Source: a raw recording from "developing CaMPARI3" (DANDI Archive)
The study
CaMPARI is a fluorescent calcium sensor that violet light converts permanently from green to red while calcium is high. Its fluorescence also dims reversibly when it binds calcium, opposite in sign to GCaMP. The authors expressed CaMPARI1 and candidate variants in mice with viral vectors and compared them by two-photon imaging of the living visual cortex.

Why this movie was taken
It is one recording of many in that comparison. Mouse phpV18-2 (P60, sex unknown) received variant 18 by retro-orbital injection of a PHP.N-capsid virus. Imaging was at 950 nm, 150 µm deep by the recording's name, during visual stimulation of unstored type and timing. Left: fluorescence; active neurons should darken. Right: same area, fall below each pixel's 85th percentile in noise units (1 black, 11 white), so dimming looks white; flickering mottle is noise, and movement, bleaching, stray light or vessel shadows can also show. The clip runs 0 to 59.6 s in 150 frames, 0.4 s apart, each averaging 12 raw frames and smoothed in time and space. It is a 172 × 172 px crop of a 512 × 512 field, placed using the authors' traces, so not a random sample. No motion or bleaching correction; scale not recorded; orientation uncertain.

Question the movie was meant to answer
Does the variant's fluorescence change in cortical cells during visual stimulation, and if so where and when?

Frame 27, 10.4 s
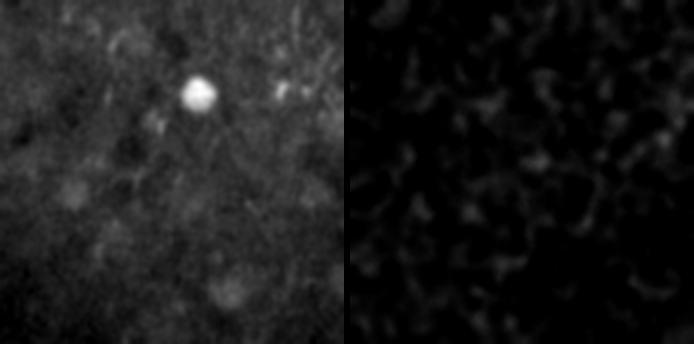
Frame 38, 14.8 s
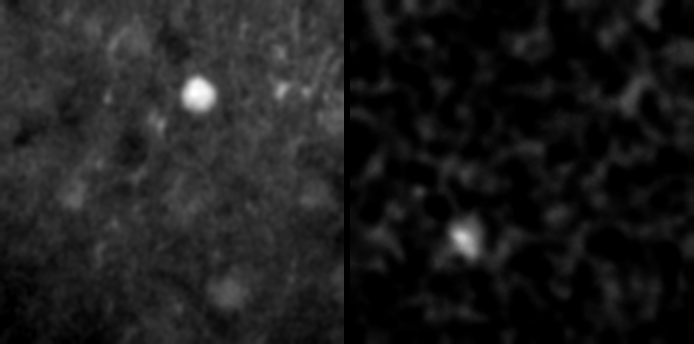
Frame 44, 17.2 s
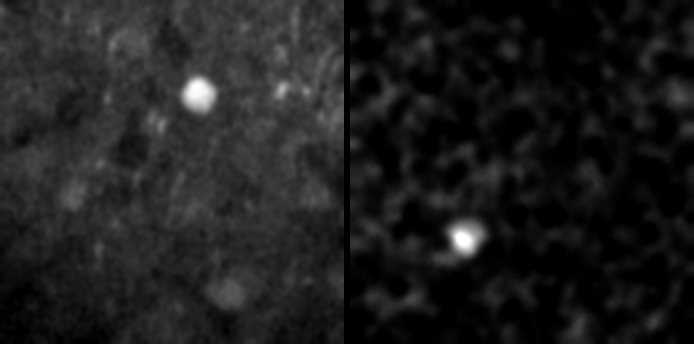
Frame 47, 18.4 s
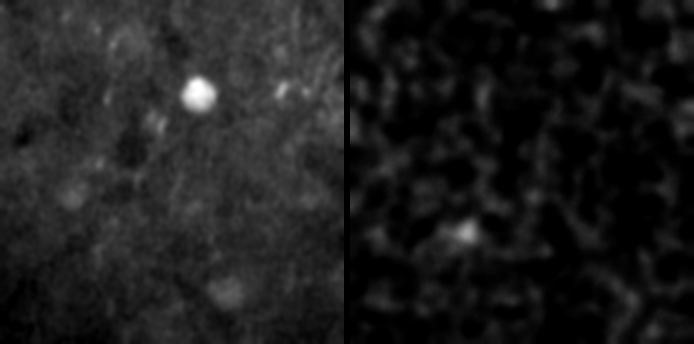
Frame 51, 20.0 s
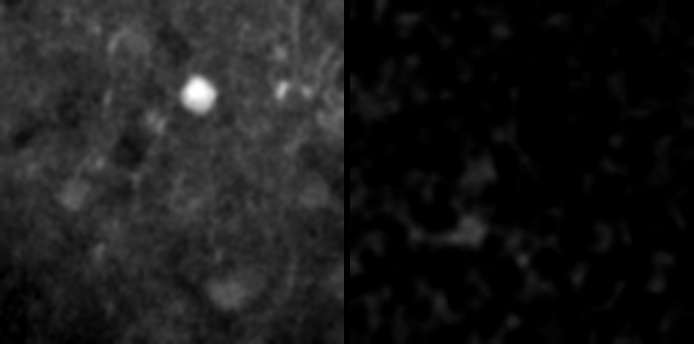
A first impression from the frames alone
One soma dims fast, holds, half recovers, pauses, then finishes slowly. Seen: the soma-sized deficit is strong at 14.8 s, fuller at 15.2 s, still strong at 16.8 and 17.2 s, much reduced at 18.4 s, and a broad weak remnant at 20.0 s. By the earlier notes, the cell loses about three quarters of its excess brightness and holds near half recovery at 18.4-19.6 s before completing. Known: purified CaMPARI1 releases calcium at about 0.29 per second (cited in the notes), so sensor unbinding can stretch a decay. Inference: a single unbinding process should not pause, so the shape suggests sustained firing plus a later burst, or a second slow calcium source such as mitochondrial release. It happens only once although the field-wide dimming repeats, so a spontaneous burst fits at least as well as a visual response.

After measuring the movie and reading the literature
One neuron's long dim; recovery pause unproven
One of six measured cells in a mouse visual-cortex clip really dims once for several seconds and then brightens again, but the apparent pause in its recovery is too close to the noise to show a second burst of firing or a second calcium source.

What could not be tested comes first: stimulus times, raw 30-Hz traces, this variant's calcium release rate and depth movement were not available, so the cause is inferred.

A faint neuron in mouse visual cortex goes dark for a few seconds and then returns. The sensor dims when calcium rises, so this is most simply a calcium rise. One of six measured cells does this, once in a minute. It loses about 79% of its excess brightness, the picture moves sideways by at most a tenth of an enlarged pixel, and none of the other five cells dims during the hold.

The reader's timing is roughly right. The fall is half done at 14.6 s, after a weak ramp from 12.4 s. The deficit eases from -65 to -55 units until 17.2 s, reaches about -30 by 18.4 s, stays there to 19.6 s and is gone by about 22.6 s.

The interpretation hangs on the pause, which is not established. A single exponential of 2.6 s (1.8-3.9 s) leaves residuals as small as ordinary noise. Noise alone gives as much apparent pause in about 20% of trials using other patches, or about 5% using the cell's own quiet periods. A true 1.2-s pause would be detected only 27% of the time, so a second burst is not excluded. Averaging and smoothing make the four shelf points only one or two independent samples. Three of five other cells are also slightly dim during the shelf, which weakens a private cause.

Known CaMPARI1 release, 0.29 per second, is compatible, but recovery here starts faster (0.43 per second, p 0.16). Mitochondrial release has no specific support: mitochondrial transients in living cortex mostly last a minute or more.

That it happens once does not favour a spontaneous burst. A related protocol uses eight grating directions, five times, 4 s each with 4 or 8 s gray; forty 8-s trials last 320 s and this recording 321 s (inference). Field brightness in this clip has a 7.9-s rhythm (p 0.015), present without the event. A one-minute clip would show each direction about once. Against this, none of five other movies shows the rhythm significantly, and the first half of this one alone peaks at 9.3 s.

During the shelf the remaining dimming lies mostly in the upper soma (p 0.02 after searching angles, chosen after looking). It could be a process, another cell or noise.

Three of five other movies have a cell that dims and recovers over seconds; one of the three shows a nominal pause. Grating-evoked dimming of V1 cells with CaMPARI is already published (PMC9871923). What remains is one more example with variant 18 and an unproven shelf.

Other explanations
1. Continued or second firing at about 19 s: fits place it at 19.2-19.3 s with 25-35 units added, lowering rms from 4.5-4.9 to 3.6-4.2 with three more parameters; pause p = 0.05-0.22. About 22%, not excluded.
2. Local compartment, overlapping process or second cell: late deficit in the upper soma (p about 0.02, post hoc). About 15%, overlaps rival 1.
3. Neuropil or shared change: the shelf survives without subtraction, but the field brightens from about 420 to 437 at 19-21 s and 3 of 5 other cells dip slightly during the shelf. Can contribute to the shelf; cannot make the main dim.
4. Mitochondrial release: untested, no specific evidence. In V1/M1 mitochondrial transients mostly last 60 s or more and about 3.5% of somatic cytosolic events couple to them (PMC6872662). About 2%.
5. Depth shift or vessel shadow as the cause of the main dim: 0 of 5 other cells dim in the hold. About 2%.

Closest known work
Nearest: PMC9871923 (opened, passages): same dimming readout, 950 nm, 30 Hz, V1, 4-s gratings; reports tuned and oriented cells that dim. Differs: CaMPARI1/2 by local AAV injection; no recovery-shape analysis in the passages read. Left as new after it: only one example with variant 18, and an unproven shelf.
PMC6202339 (opened, passages): CaMPARI1 k_off 0.29/s, CaMPARI2 1.43/s; V1 responses to gratings. Differs: no variant 18.
PMC6872662 (opened, passages): mitochondrial and cytosolic calcium in V1/M1; mitochondrial transients mostly 60 s or more. Differs: other sensors, matrix calcium rather than release into the cytosol.
PMC10570384 (opened, passages): CaMPARI photoconversion mapping; no comparable dynamic traces in the passages read.
PMC5138832 (abstract only): slow high-affinity calcium indicators distort transient shape; GCaMP, not CaMPARI.

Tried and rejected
Rejected: lateral motion (at most 0.1 enlarged px); shared dimming as the cause of the hold (0 of 5 other cells). Not rejected: a small shared part in the shelf (3 of 5 cells slightly dim). Neuropil subtraction as sole cause. Two-event fit (weakly significant at best). A first shelf statistic (p 0.52) was weak and replaced by the pause fit with a power check. Call-24 p values for other5 and other2 (noise underestimated for bright cells). A universal 8-s rhythm (0 of 5 other movies).
Processing: 12-frame averaging plus 0.4-s temporal smoothing correlates neighbouring points, so a 4-point shelf is only about 1-2 independent samples and noise can produce it; this was kept in the null tests by using noise from the same processed movie. Spatial smoothing (1 raw px, left panel) cannot move signal across the soma but makes the half-soma split less independent. The excerpt was placed on the clearest dip, so the main dim is selected, and its rarity cannot be judged. Traces come from 8-bit video with gamma inverted; raw data were unavailable.

